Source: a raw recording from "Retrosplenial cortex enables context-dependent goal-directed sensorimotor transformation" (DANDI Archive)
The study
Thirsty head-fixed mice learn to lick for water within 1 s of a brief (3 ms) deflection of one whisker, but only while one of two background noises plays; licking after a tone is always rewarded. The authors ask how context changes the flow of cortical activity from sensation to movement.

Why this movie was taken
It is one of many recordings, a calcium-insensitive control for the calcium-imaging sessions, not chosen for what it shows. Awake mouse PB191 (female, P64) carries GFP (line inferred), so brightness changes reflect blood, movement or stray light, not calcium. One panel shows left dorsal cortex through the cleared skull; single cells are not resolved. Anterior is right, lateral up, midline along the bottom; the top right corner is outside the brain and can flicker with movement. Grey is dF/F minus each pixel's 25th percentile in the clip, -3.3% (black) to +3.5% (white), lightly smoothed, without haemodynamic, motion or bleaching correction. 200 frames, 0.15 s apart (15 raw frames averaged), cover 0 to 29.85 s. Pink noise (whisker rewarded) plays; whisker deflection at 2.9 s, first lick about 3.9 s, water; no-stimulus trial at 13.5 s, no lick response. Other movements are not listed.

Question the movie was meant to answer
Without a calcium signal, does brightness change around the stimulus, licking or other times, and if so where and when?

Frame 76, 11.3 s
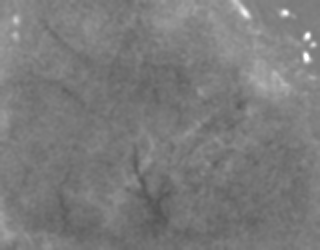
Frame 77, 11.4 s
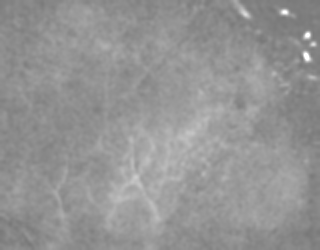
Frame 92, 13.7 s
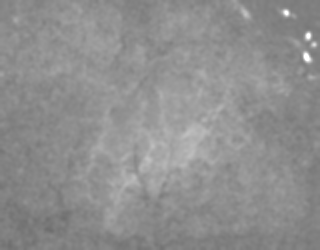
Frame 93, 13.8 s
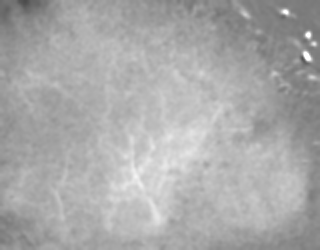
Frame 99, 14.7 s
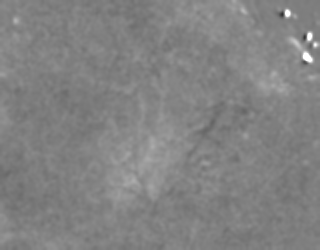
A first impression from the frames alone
The territory that filled with blood at 8.9 s later becomes a sharply bounded bright patch lasting more than 10 s. Seen: the medial cortex and its anterior strip are about 2.5-3% dark at 8.4-9.3 s. Nearly the same fan-shaped territory then turns bright: first only the arterial tree (11.3-13.7 s), then the tissue (from about 14.4 s), strongest at 22-28 s. It persists through several brain positions, shadows and changes in the glints outside the brain, and fades within about 0.5 s at 28.1-28.5 s. A matching outline for filling and later deficit suggests one arterial supply unit. Established: dilation can be followed by undershoot, and arterioles oscillate slowly. Inference: a prolonged local constriction or altered vascular set point, which in a calcium recording would look like sustained medial activation. A percentile baseline, bleaching or lasting displacement could still shape it.

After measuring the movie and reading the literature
Same cortical patch darkens, then stays bright
In one of six recordings, from a mouse whose fluorescence cannot report nerve activity, a patch of cortex near the midline darkened as if filling with blood and later stayed brighter than its surroundings for 14 to 18 seconds; a second session of the same mouse shows the same patch swinging both ways for shorter times, but the cause of the long bright state is not established.

What could not be tested comes first. Vessel width was not measured, no reflectance channel exists, and raw frames could not be registered. During the bright phase itself the artery signal and the patch do not covary (r -0.10), so constriction of the visible arteries is not shown to sustain it.

The mouse carries GFP, so brightness mainly reports light absorbed by blood, plus movement. Near the midline, around a forked vein and along an anterolateral strip, cortex darkened at 8.4-9.3 s, with branching vessels darkest. Later the same ground turned bright. The two maps correlate at about -0.93. Against its surroundings the patch went from -1.0% to +0.4% at 14-18 s and +1.2% at 22-28 s, and stayed above 0.3% from 16 s to the end. Its swing, 2.8%, exceeds that of 30 displaced masks.

The first reading needs trimming. The patch did not vanish in half a second: nearly all of the cortex dimmed and local contrast fell only from 1.35 to 0.9%. Its lateral border is a slope of about 1 mm, and the same territory was already dark at 1-2 s. Matching outlines show that it fluctuates as a unit, not that filling caused the later deficit; other GFP mice also have anticorrelated epochs.

Around the dark event, arteries recover at 10.05 s and the patch at 11.4 s, the order expected if arteries set local blood volume. That lead is weaker than it looks: p is 0.12 here and 0.03 in the other session, and the lag shrinks to 0-0.15 s once the vein signal is removed.

Movement is the main rival. The rise has steps at position changes, and ten motion/relief components fit 89% of it and leave no late excess. Yet in frames best matched for glints, distant vessels or vein brightness the patch is still about 1% brighter late than early.

The long bright state occurs in 1 of 6 movies. The other session of this mouse shows the same territory dark, then bright for 4-6 s. Two other GFP mice show dark territories that later brighten for under 3 s. Two calcium movies cannot test it.

The source shows GFP only as trial averages re-zeroed before each stimulus. Territory-aligned, artery-driven vasomotion is known in anaesthetised rats, and patchy vasomotion in awake mice. What is left is one example of a long one-sided state, best read as local low blood volume enlarged by posture and venous changes, about 65% likely.

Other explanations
1. Lasting displacement, tilt or focus change as main cause: about 17%. For: steps; ten motion/relief components fit 89% of contrast (shifted series: mean 52%, 95th percentile 68%) and leave a flat residual (dark 0.03, mid 0.46, late 0.44, early 0.43), though relief pixels adjoin the patch and may carry blood signal. The left corner alone fits 52% (null 20%); the right 43% (null 49%). Against: the difference survives matching in every late frame (best matches are not identical positions, corner distance 0.22-0.36 versus 0.15 for adjacent frames) and the shape repeats in another session. 
2. Venous emptying in licking or posture as main cause: about 13%. For: contrast-vein r 0.60 and 0.72-0.74 in the two sessions, zero lag, step at 22.5 s. Against: patch is present at 14-18 s with vein signal about 0.01; vein-matched frames still differ by 1.16%. 
3. Post-dilation undershoot started by the 8.9 s event: about 10% as the trigger within the vascular reading; the peak comes 17 s later. 
4. Outline match is partly what any dominant mode gives (variance map vs bright map r 0.84, first local component 55-56%); the other GFP mice also have epochs anticorrelated at -0.93 to -0.94, so matching outlines are not special evidence. 
5. Bleaching or scaling: about 1%.

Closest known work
Nearest: PMC12715225 (opened): anaesthetised rat, haemoglobin imaging; vasomotion near 0.1 Hz driven by the arterial tree and aligned to middle cerebral artery territories, largely independent of neural activity. Same: territory-shaped blood change. Differs: anaesthetised, oscillating. What is left as new: one example in an awake, task-performing mouse of a one-sided bright state lasting 14-18 s. 
PMC12361817 (opened): awake mouse laser speckle; vasomotion patchy and transient, arteries leading veins by about 0.33 s. Differs: flow, small field. 
PMC12119086 (opened): GFP brightness in behaving mice, widefield and two-photon, changes with blood and varies across cortex. Differs: event averages in V1 and ACC, no territory map in passages read. 
PMC12604857 (opened): blood-volume undershoot at 2-4 s after brief whisker stimulation, lost on ablation of nNOS neurons. Differs: much shorter. 
PMC11931294, PMC7758068, PMC11406265: search listing only, not opened.

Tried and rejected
Artery leading tissue as general proof: withdrawn; it holds around the dark event but not in the bright epoch, is non-significant in the main movie, and the lag depends on the vein signal. Percentile baseline as cause: it cannot create a change between epochs, and a zero-mean baseline gives the same two-way swing. Bleaching: wrong sign. 15-frame (0.15 s) averaging and 0.8 px smoothing: too short and too small to make a 10 s, millimetre-wide patch, but averaging can blur movement inside a frame. Excerpting: matters; a 30 s clip holds one event, which runs to the clip's end, so its full length and its rarity are unknown, and the 25th-percentile baseline depends on the clip. Repeated frames: none; frame 101 blank. Motion regression counts against me and is reported as such. Abrupt 0.5 s fade: rejected.

